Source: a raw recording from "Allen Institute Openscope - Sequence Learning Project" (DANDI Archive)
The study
Head-fixed mice passively watched three natural movie clips (A, B, C) while two-photon microscopy imaged four visual cortical areas at two depths each. Random-order sessions came before and after training on the fixed sequence A-B-C. The collection was made to ask whether cortical neurons come to predict a learned sequence, and whether this is common to several areas.

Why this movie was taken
It is one excerpt of many, not chosen for its content: a random-order session after three A-B-C training sessions, 11 min in. Awake male mouse 680787, 110 days old, Cux2-CreERT2;Camk2a-tTA;Ai93(TITL-GCaMP6f); primary visual cortex (V1), 159 µm deep. GCaMP6f in upper-layer excitatory neurons brightens when a cell fires. Left: fluorescence. Right: same field as dF/F against each pixel's median in this clip, 0 (black) to +26% (white), so steady brightness is removed; flickering speckle is noise. 142 frames, about 0.42 s apart (4 raw frames averaged), 0 to 59.26 s; 1.21 µm per pixel. Motion-corrected, cropped, shrunk, smoothed; fixed contrast. Stimuli change every 2 s; grey is a blank screen. From 0.8 s: A, grey, A, B, grey, C, B, C, A, B, C, C, B, C, B, grey, B, grey, B, B, B, A, A, A, grey, C, C, C, A, grey. Mean running speed: 1 cm/s in the first 3 s, then 0.

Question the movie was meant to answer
Which cells, if any, change brightness, when, and does this relate to the clip or grey screen shown?

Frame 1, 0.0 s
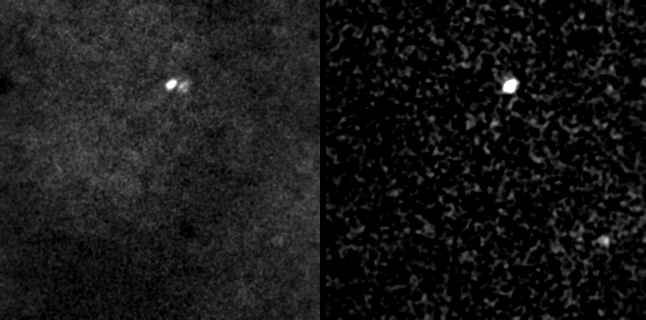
The tissue is layer 2/3 of V1 in an awake mouse, where Cux2-lineage excitatory neurons express GCaMP6f. These pyramidal cells combine thalamocortical input relayed through layer 4 with local recurrent and feedback input. Spikes open voltage-gated calcium channels, and calcium binding brightens the sensor within about a hundred milliseconds and fades over roughly a second, so each frame reports recent firing rather than single spikes. In other work, upper-layer firing is sparse and selective, with few cells driven by any one scene. Random-order clips after A-B-C training test whether responses follow the current clip alone or also what preceded it.

At this moment almost the whole population is quiet, and resting GCaMP makes only a dim, diffuse neuropil haze. Two adjacent soma-sized bodies stand out, but only the dimmer one is well above its own median in dF/F, so it has probably just fired. Its brighter neighbour is near its median, suggesting steadily high fluorescence, perhaps from sensor-filled or unhealthy cytoplasm or sustained activity. A second, weaker candidate, far from this pair, coincides with a faint body in the raw fluorescence. The first listed clip starts at 0.8 s, so neither signal can be a response to it; earlier input or slow running are possible causes.

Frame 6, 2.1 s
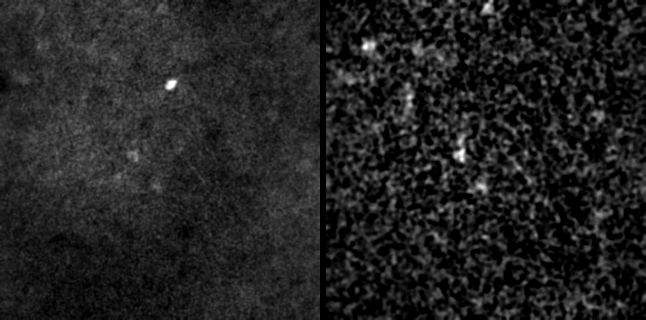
The neuron beside the steadily bright cell stops firing and clears its calcium: its signal shrinks through 0.8 s and is gone by 1.3 s, a decay fitting GCaMP6f as pumps and buffers restore resting calcium. Its neighbour stays bright but near its median, supporting steady high fluorescence. The weaker distant candidate vanished within 0.4 s, so it was a very small event or noise.

Clip A begins at 0.8 s, yet the population stays almost silent until 2.1 s, when several scattered sites rise together, two of them visible as faint bodies in raw fluorescence. A diffuse rise accompanies them, probably neuropil, meaning many axons and dendrites active at once. A lag of about 1.3 s is too long for an onset response, so a later scene in A could be driving these cells; arousal, running or slight focal shift could also brighten the field. One frame and one presentation cannot decide.

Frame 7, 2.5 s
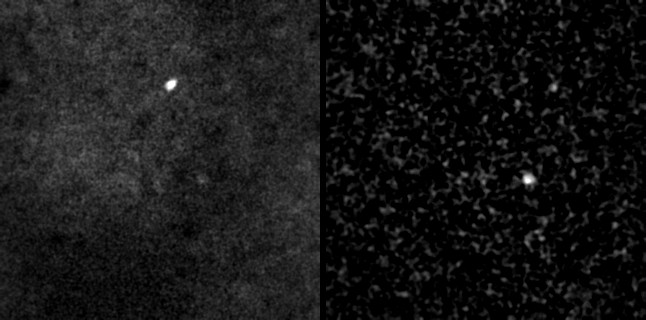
A single neuron has probably just fired late in clip A, about 1.7 s after onset. One compact, soma-sized site absent at 2.1 s now stands well above its median and coincides with a faint body in raw fluorescence. Its neighbours stay quiet, fitting the sparse, selective firing known for layer 2/3, so a particular scene late in A could have driven it; spontaneous firing is equally possible from one presentation.

The sites that rose together at 2.1 s have all fallen to near background, and the diffuse rise of nearly 3% has gone too. Calcium from a brief burst could largely clear in 0.4 s. The tissue's fine structure did not move sideways or lose sharpness at 2.1 s, so a focus shift has no direct support, although a very slight one cannot be excluded. Neuropil is the likelier reading of the diffuse part: in other recordings from layer 2/3 of mouse V1, its activity is coherent over at least 200 µm (PMC5519560). What drove it, a scene in A or arousal around the slight running, is still open.

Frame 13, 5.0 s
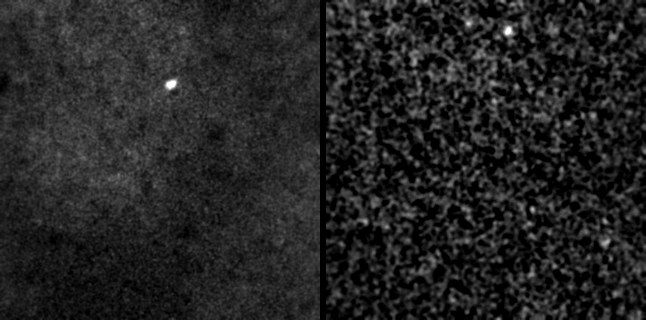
The population falls silent after clip A, then a few cells fire around the end of the grey screen. The neuron that fired at 2.5 s is dark by 2.9 s, when the cell beside the steadily bright body rises again, as it had before 0.8 s. It has almost cleared by 3.4 s. One event preceded clip A and the other fell at its end, so neither clearly ties this cell to a scene.

Through 3.8 and 4.2 s almost nothing fires under grey. At 4.6 s a distant neuron brightens strongly, visible as a faint body in raw fluorescence, along with weaker sites. It and one weak site persist, dimmer, at 5.0 s, as expected of decaying calcium. A diffuse rise strengthens meanwhile, probably neuropil carrying many active inputs.

Clip A returns at 4.8 s, so the later neuropil rise could be an onset response, although the first A evoked none. The 4.6 s firing seems to precede it, but averaging blurs that order; spontaneous activity or arousal remain possible.

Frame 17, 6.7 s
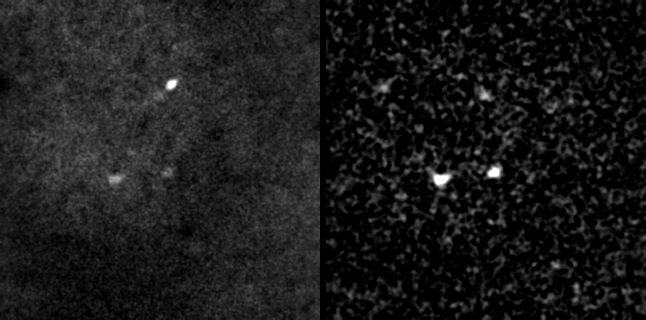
Layer 2/3 stays quiet through most of the second clip A, then a small group of neurons fires together at its end. The cell that fired at 4.6 s has almost cleared by 5.5 s, and no clear cell event follows until 6.7 s. Then two neurons about 65 µm apart rise steeply within one frame, by roughly a third, and appear as distinct bodies in raw fluorescence, fitting bursts of spikes. Two weaker sites join them. The background is dark, so a whole-field focus shift is unlikely.

One weaker site lies close to the steadily bright body but on the other side of it from the neuron that fired before 0.8 s and at 2.9 s, about 32 µm from that neuron, so it is a different cell. The earlier neuron is silent now and gives no sign of preferring A's final scene. The two strongest cells could be driven by that scene, although neither fired at the end of the first A. B starts at 6.8 s and averaging may include its onset; spontaneous co-firing also remains possible.

The diffuse signal dips at 5.5 s and rises again to nearly 3% at 5.9 s, so it is not a simple onset response. Changing scenes within A or a drifting baseline could both do this.

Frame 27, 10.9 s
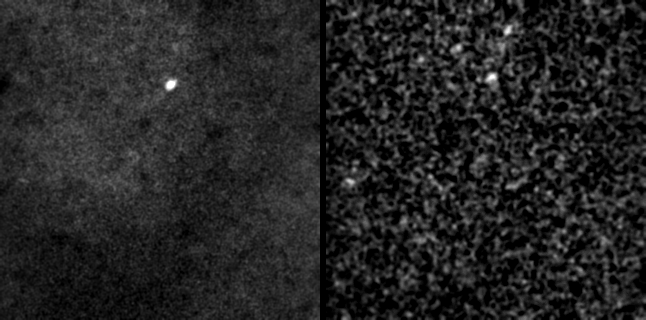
Layer 2/3 handles clip B with brief activity in different single cells, then goes nearly silent under grey. The two neurons that fired together at the end of A are fading at 7.1 s, have cleared by 7.6 s and stay dark during B, so their firing was a short burst that B did not sustain. A separate small site brightens at 7.6 s, about 0.8 s into B, and is gone by 8.0 s. At 8.4 s, still 1.6 s into B, another neuron rises sharply together with a broader second site. It remains bright at 8.8 s and is gone by 9.2 s, so it fired while the clip was playing and grey did not start it. A late scene in B could have driven it, but one presentation cannot exclude spontaneous firing.

At 9.7 and 10.1 s no cell clearly fires and the diffuse signal is low, perhaps from reduced visual drive. At 10.5 s a small site fires before the grey ends. At 10.9 s, just after C begins, the diffuse signal has risen by about 3% and the neuron that fired at 4.6 s, around the last return from grey, fires again. That coincidence hints at a response to renewed contrast. The strongest spot lies on the rim of the steadily bright body, where slight displacement could mimic firing.

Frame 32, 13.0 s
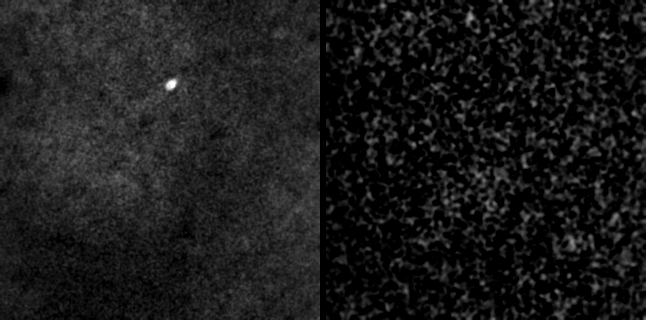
Layer 2/3 answers clip C, as it did A and B, with brief firing in a few cells, while the diffuse signal stays raised through most of the clip. The compact sites seen at 10.9 s are mostly gone by 11.3 s, but the diffuse rise persists, at about 2 to 3% from 11.3 to 12.2 s, before easing to under 1% by 13.0 s. A rise lasting more than a second after grey, with the tissue's fine structure unshifted, fits neuropil carrying visual input better than a momentary displacement. One soma-sized site brightens weakly at 11.3 s and clears by 11.8 s, fitting at most a few spikes.

At 12.2 s, about 1.4 s into C, the cell beside the steadily bright body fires again, with a weaker distant site. A dim trace remains at 12.6 s, consistent with calcium decay. This cell has now fired under grey, at the end of A and during C, so spontaneous bursting or broad tuning is likelier than preference for one scene.

B has begun by 13.0 s, yet no cell clearly fires, so this switch evokes no visible immediate response in cell bodies.

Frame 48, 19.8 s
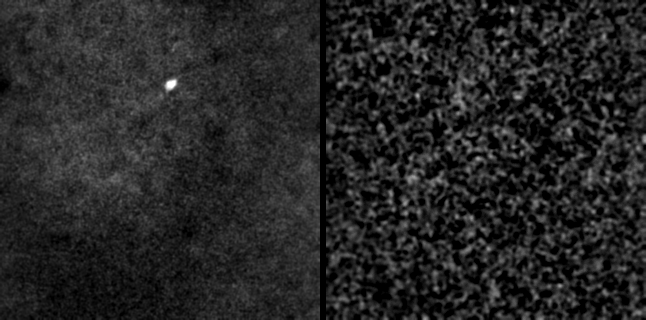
Layer 2/3 passes through B, C, A and into another B with small, changing sets of active neurons, and one neuron repeats its earlier firing late in B. The strongest is a neuron near the edge of the field: it begins at 13.4 s, 0.6 s into B, gains about half its local brightness by 13.9 s and fades through 14.7 s, fitting a brief burst. A second, distant neuron fires at 14.3 s. The cell that fired late in B at 8.4 s also begins to rise at 14.3 s and peaks at 14.7 s, 1.9 s into this B, then is gone by 15.1 s as C begins. Two responses near the same point make tuning to B's closing scenes plausible.

Late in C, at 16.4 s, an adjacent pair of small sites brightens weakly. Only marginal spots appear in A at 17.7 s. At 18.5 s, the same 1.7 s into A at which a neuron fired at 2.5 s, no cell clearly fires, which weakens my suggestion that a late scene in A drove it.

At 18.9 s, about when B begins, one neuron fires for a single frame and the diffuse signal jumps from about 2% below its median to nearly 3% above. It stays raised to 19.8 s. Visual input to neuropil or arousal could cause this.

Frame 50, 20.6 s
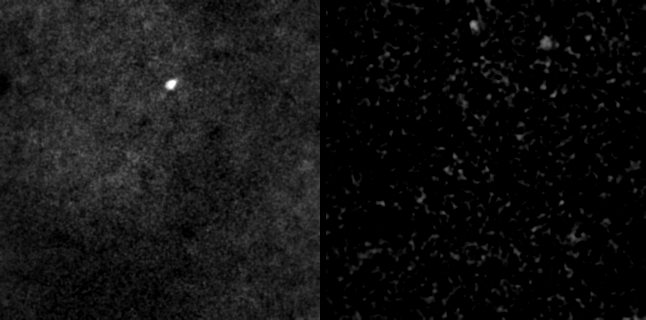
Layer 2/3 loses its diffuse signal late in clip B, as it did in the previous B. The field-wide signal is weaker at 20.2 s and by 20.6 s has dropped by about 4% in one frame, with B still playing. The B before it showed the same kind of drop, between 14.3 and 14.7 s. A loss of shared input during B's closing scenes, with calcium then clearing from axons and dendrites, would explain both. A fall across the whole field also fits a change in arousal or baseline, but the tissue's fine structure does not shift. The mouse is not running, so locomotion is an unlikely cause.

The neuron that fired late in both previous B clips shows at most a marginal signal at 20.2 s, so its response, if tuned to B, varies strongly between repeats. A site at the very edge of the field brightens at 20.2 s, 1.4 s into B. Against the lowered background, two faint soma-sized sites stand out at 20.6 s. Both are near the limit of detection, so they suggest a few spikes at most. C starts at 20.8 s, so its visual response is an unlikely source.

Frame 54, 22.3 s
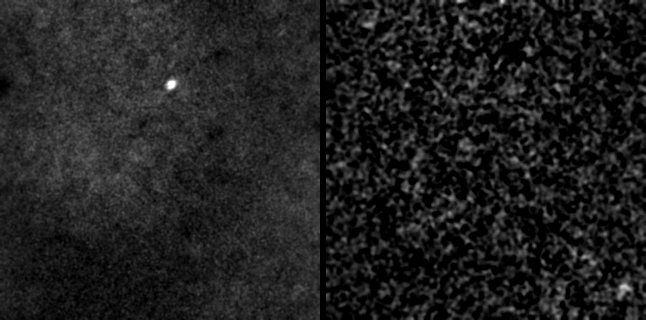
Layer 2/3 is nearly silent as clip C begins, then one neuron probably fires late in the clip. The faint pair at 20.6 s is gone by 21.0 s, so each fired at most a few spikes and C did not sustain them. No cell stands out clearly until 22.3 s, about 1.5 s into C, when a soma-sized site far from the steadily bright body rises, matched by a faint body in raw fluorescence. A second site is weaker and less certain.

The cell beside the bright body, which fired 1.4 s into C at 12.2 s, shows no clear signal now. This repeat therefore gives no support for its tuning to that scene, though trial-to-trial variability could explain the miss.

The diffuse signal rises at 21.4 s, falls at 21.9 s and returns more strongly, to about 2%, at 22.3 s within the same clip. The first C had kept it raised for most of the clip, so C does not set a fixed course. Changing scenes, arousal or baseline fluctuation could all contribute.

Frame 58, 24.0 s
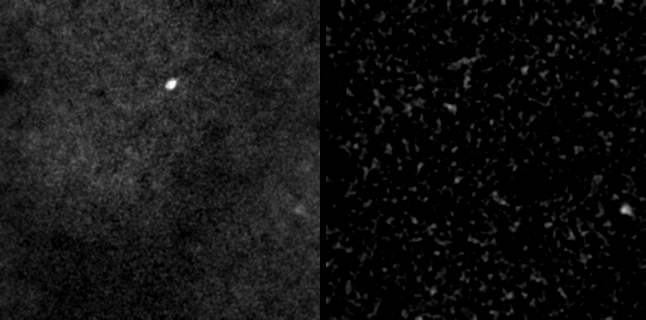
Layer 2/3 answers the immediate repeat of clip C with two neurons firing one after the other, rather than a shared onset response. The cell active late in the first C has cleared by 22.7 s, and no cell clearly fires at 23.1 s, just after the repeat begins at 22.8 s. At 23.5 s a neuron rises steeply, visible as a body in raw fluorescence, and is gone by 24.0 s, fitting a brief burst. By then a different, widely separated neuron has brightened, also visible in raw fluorescence.

These cells could prefer successive scenes about 0.7 and 1.2 s into C. However, no cell stood out at matching times in the C just before, so the clip alone does not reliably drive them. Adaptation, the preceding clip or spontaneous firing could account for the difference.

The diffuse signal falls, partly recovers at 23.5 s and drops by about 2% at 24.0 s, within C. The second neuron brightens against that fall, supporting genuine local firing.

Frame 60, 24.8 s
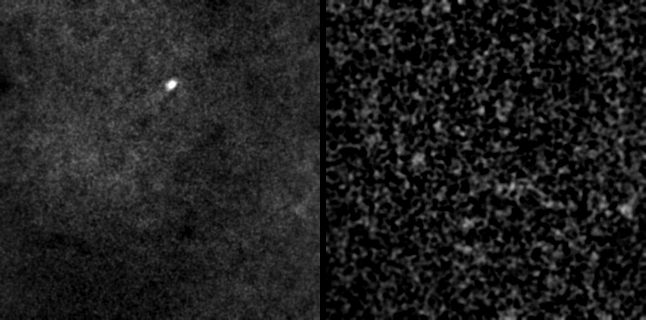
One layer 2/3 neuron keeps firing through late clip C, then its calcium falls as B begins. Already bright at 24.0 s, it brightens further at 24.4 s, about 1.6 s into C, and appears as a faint body in raw fluorescence. Calcium from a single brief burst would normally be fading by then, so this cell probably added spikes over several hundred milliseconds. Sustained drive from C's closing scenes could do this, as could a spontaneous burst train. At 24.8 s its signal is much weaker although the surrounding signal has risen, fitting calcium clearance once firing slows or stops.

The diffuse signal rises by about 3% across the field at 24.8 s, at the nominal switch to B, with faint streaks but no new cell that clearly stands out. A similar jump accompanied the previous switch to B, at 18.9 s. Averaging over 0.4 s blurs whether the rise began before the clip, so visual input to neuropil and a coincident change in arousal or baseline both remain possible.

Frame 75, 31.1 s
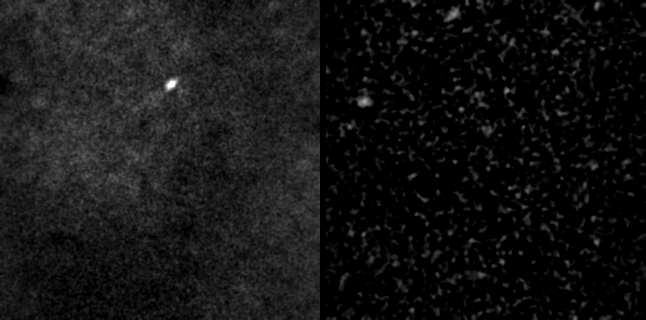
Layer 2/3 passes through B, C and B with few clear cell events, then the neuron that fired late in two earlier B clips fires again, more strongly. It begins at 30.3 s, 1.5 s into B, peaks at 30.7 s with about half again its local brightness, and is already fading at 31.1 s, so grey at 30.8 s did not start it. Its firing at 8.4 and 14.7 s came at the same point in B, and it has not clearly fired in any other clip. Spontaneous bursting is now a poor explanation; one of B's closing scenes probably drives it. Its size varies greatly, because the B clips beginning at 18.8 and 24.8 s gave only marginal signals. In other V1 recordings, too, responses to a movie keep their timing better than their size (PMC8397750).

Elsewhere the cell fading at 24.8 s has cleared, a small site fires at 26.9 s just after C begins, another late in C at 28.6 s, and another 0.6 s into B at 29.4 s. The site at the field's edge that brightened 1.4 s into B at 20.2 s does so again at 26.1 s.

The diffuse signal builds through the first B and falls as C begins; in the second B it peaks at 29.8 s and drops by 30.3 s. Both courses, a rise in B and a fall near its end, resemble the B at 18.8 s.

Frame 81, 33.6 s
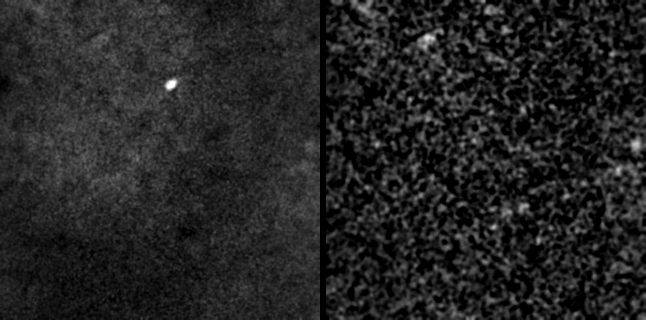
Layer 2/3 falls almost silent under grey, then activity returns around the start of B. The neuron that fired late in B is dark by 31.5 s, so it did not keep firing into the blank. No cell clearly fires through 32.4 s, and the diffuse signal stays about 2% below its median, as expected when visual drive is weak.

At 32.8 s, the nominal onset of B, one compact site brightens sharply; it persists at 33.2 s and is almost gone by 33.6 s, fitting a brief burst. This is the neuron that fired at 4.6 and 10.9 s, so it has now been active around three of four returns from grey, into A, C and B in turn. That favours a response to renewed contrast over preference for one clip. Averaging blurs whether it fires just before or just after the switch. By 33.6 s, 0.8 s into B, the neuron near the field's edge that fired 0.6 to 1.1 s into B at 13.4 to 13.9 s is active again, more weakly, and a broader site has risen elsewhere.

The field-wide signal climbs from 32.8 s and jumps to about 3% above its median at 33.6 s. Rises also followed the two earlier greys, so neuropil driven by the returning clip is now the more plausible reading.

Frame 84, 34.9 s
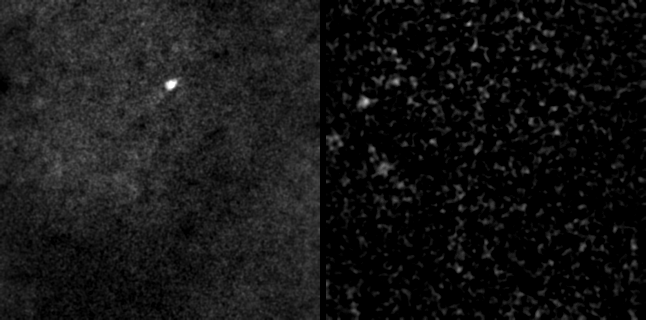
The neuron that fires late in B does so once more, as layer 2/3 shifts from one small set of active cells to another. The sites bright at 33.6 s have mostly cleared by 34.0 s, when the site at the field's edge brightens 1.2 s into B, close to its timing in two earlier B clips. At 34.5 s, about 1.7 s into B, two widely separated soma-sized sites rise. One is gone by 34.9 s. The other, which stays bright, is the neuron that fired at the same point in B at 8.4, 14.7 and 30.7 s. A weaker, broader site joins it at 34.9 s.

Grey begins nominally at 34.8 s, too late to have started the 34.5 s firing. This B followed grey, whereas the earlier ones followed A or C, so the neuron's response seems to depend on B's closing scenes and not on which clip came before.

The diffuse signal falls stepwise from 33.6 to 34.9 s, starting while B is still playing, so the blank screen did not cause its initial drop. A fall near the end of B also occurred in most earlier B clips, which fits neuropil following the clip's content, with adaptation as an alternative.

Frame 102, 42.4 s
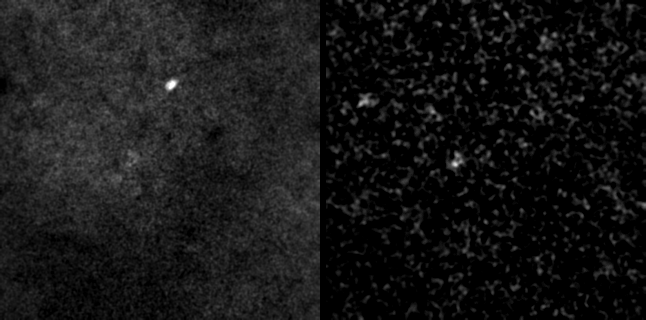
Layer 2/3 goes quiet under grey, then fires across three consecutive B clips, and the neuron tuned to B's end responds at the end of each. Through 35.3 to 36.6 s all sites are dark and the diffuse signal is steadily low. At 37.0 s, as B returns, a neuron about 43 µm from the steadily bright body gains some 70% in brightness, the largest cell event so far, and decays over the next second with a small second rise at 38.2 s. It does nothing comparable in the next two B clips, so the return from grey or spontaneous bursting could have driven it.

The B-end neuron is weakly active at 38.7 s, then at 40.3 to 40.8 s and again at 42.4 s, 1.5 to 2.0 s into each B. These responses are smaller than most earlier ones; adaptation to repeated B could explain that. The edge site fires strongly at 39.9 to 40.3 s, again a little over a second into B. At 40.8 s the neuron that fired late in A at 2.5 s is active, which argues against its being selective for A. Another site fires at 42.0 to 42.4 s.

The neuron that had fired around three returns from grey is silent at this one. The diffuse signal rises as B returns, then drops by about 2% late in the second B.

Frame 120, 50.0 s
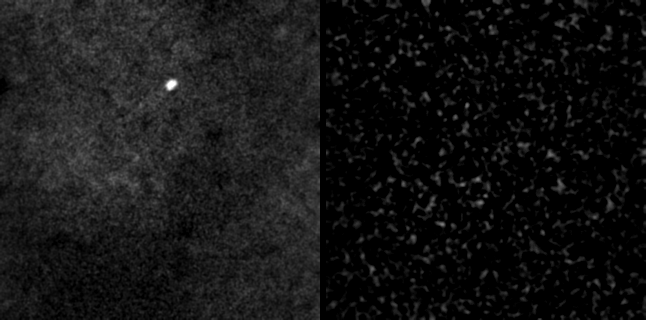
Layer 2/3 passes through three consecutive A clips with small, changing groups of firing neurons, then goes silent under grey. Both cells active at 42.4 s have cleared by 43.7 s. A neuron far from the steadily bright body fires at 43.3 to 43.7 s, 0.5 to 0.9 s into the first A. It shows nothing in the second A, then brightens at the same position at 47.5 s, 0.7 s into the third. Recurrence at a similar point makes tuning to a mid-A scene plausible, but two events cannot rule out spontaneous firing, and it was silent at this point in the earlier A clips.

Another neuron fires at 45.8 to 46.2 s, 1.0 to 1.4 s into the second A, and weakly at 47.9 s, 1.1 s into the third; it too may follow A. The strongest event is a different neuron at 47.1 s, 0.3 s into the third A, fading by 47.5 s with no counterpart in the other two. A further site fires at 47.5 s. The pair that fired together at the end of A at 6.7 s stays silent at the end of all three. Repeats of A thus recruit partly overlapping, unreliable groups.

All clear sites are dark by 48.8 s, nominally grey onset, so the blank did not silence them. Through 50.0 s the population stays quiet, as under earlier greys, fitting weak visual drive.

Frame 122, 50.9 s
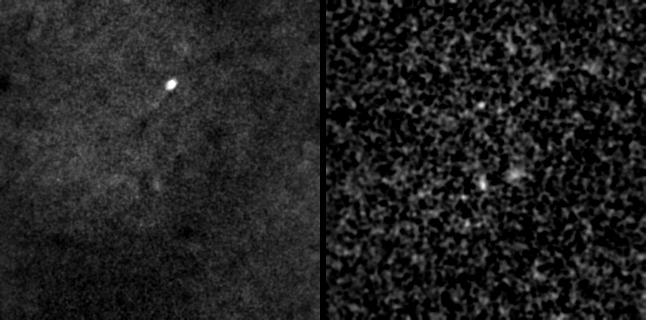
Layer 2/3 leaves its grey-screen silence at about the moment clip C begins. No cell fires at 50.0 or 50.4 s. By 50.9 s, with C nominally starting at 50.8 s, one compact neuron has risen steeply and shows as a faint body in raw fluorescence, fitting a burst of spikes. A broader site nearby may be a slightly out-of-focus cell or local neuropil, and a smaller spot near the steadily bright body is less certain.

The diffuse signal jumps across the field in the same frame. A similar rise accompanied C after grey at 10.9 s, and rises followed other greys, so I was probably too quick to dismiss that one: returning contrast could drive many axons and dendrites at once, perhaps more strongly after a blank. The steadily bright body shows no obvious rim signal this time, arguing against a large sideways shift. A small focus change remains possible, and averaging blurs whether C preceded this activity.

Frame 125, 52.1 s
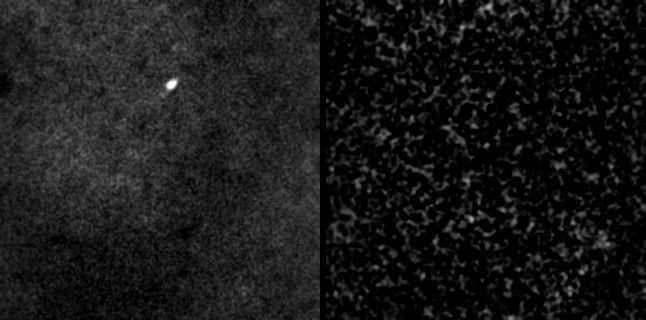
Layer 2/3 answers the first part of clip C with brief firing handed from one neuron to another, then falls nearly silent while C continues. The compact cell and its broader neighbour active at 50.9 s have faded by 51.3 s. So rapid a loss fits a few spikes better than the burst I proposed. At 51.3 s, about 0.5 s into C, a distant neuron rises steeply, faintly visible in raw fluorescence, and has cleared by 51.7 s. A scene in C could have driven it, or it could have fired spontaneously. No clear cell event follows through 52.1 s.

The diffuse signal, about 2.5% above its median at clip onset, is nearly unchanged at 51.3 s and close to its median by 51.7 s. That course fits neuropil responding transiently to returning contrast after grey, then adapting as calcium clears. The loss is nearly field-wide, but the steadily bright body keeps its size and place and the tissue's texture does not shift, so a focus change has little support. Arousal or baseline change remains possible.

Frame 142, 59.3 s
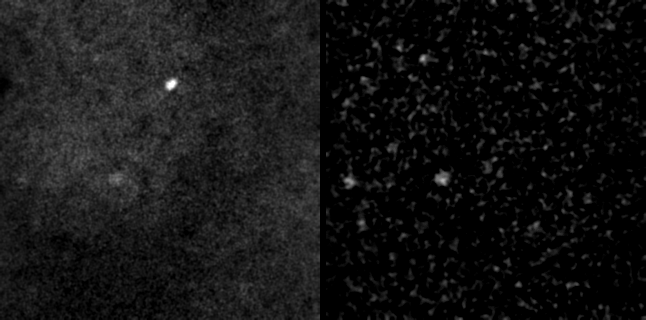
The pair of neurons that fired together at the end of A at 6.7 s fires together again at the end of the last A. One starts at 58.4 s, 1.6 s into A; by 58.8 s it has gained about half its local brightness and its partner, about 65 µm away, has joined it. Both fade by 59.3 s, so this activity began during A and grey at 58.8 s did not start it. The matching phase makes A's closing scenes the likely drive. The pair was silent at the end of the other five A clips, so the response is unreliable, and spontaneous co-firing is not fully excluded.

Before that, firing is sparse. About 0.6 s into the second C, at 53.4 s, a site at the field's edge fires strongly and a weaker one brightens nearer the steadily bright body. The edge site fires again at 55.5 s, 0.7 s into the third C, but it was not clearly active 0.5 s into the C at 50.8 s. At 54.6 s, late in the second C, another neuron is active with a weaker distant partner. Only weak sites appear later in the third C and in mid-A.

A small site that was active at 10.5 to 10.9 s is also bright at 59.3 s. The diffuse signal is below its median, which favours local spiking. Overall, a few neurons follow a clip's scenes amid changing, sparse activity; nothing here tests sequence prediction.

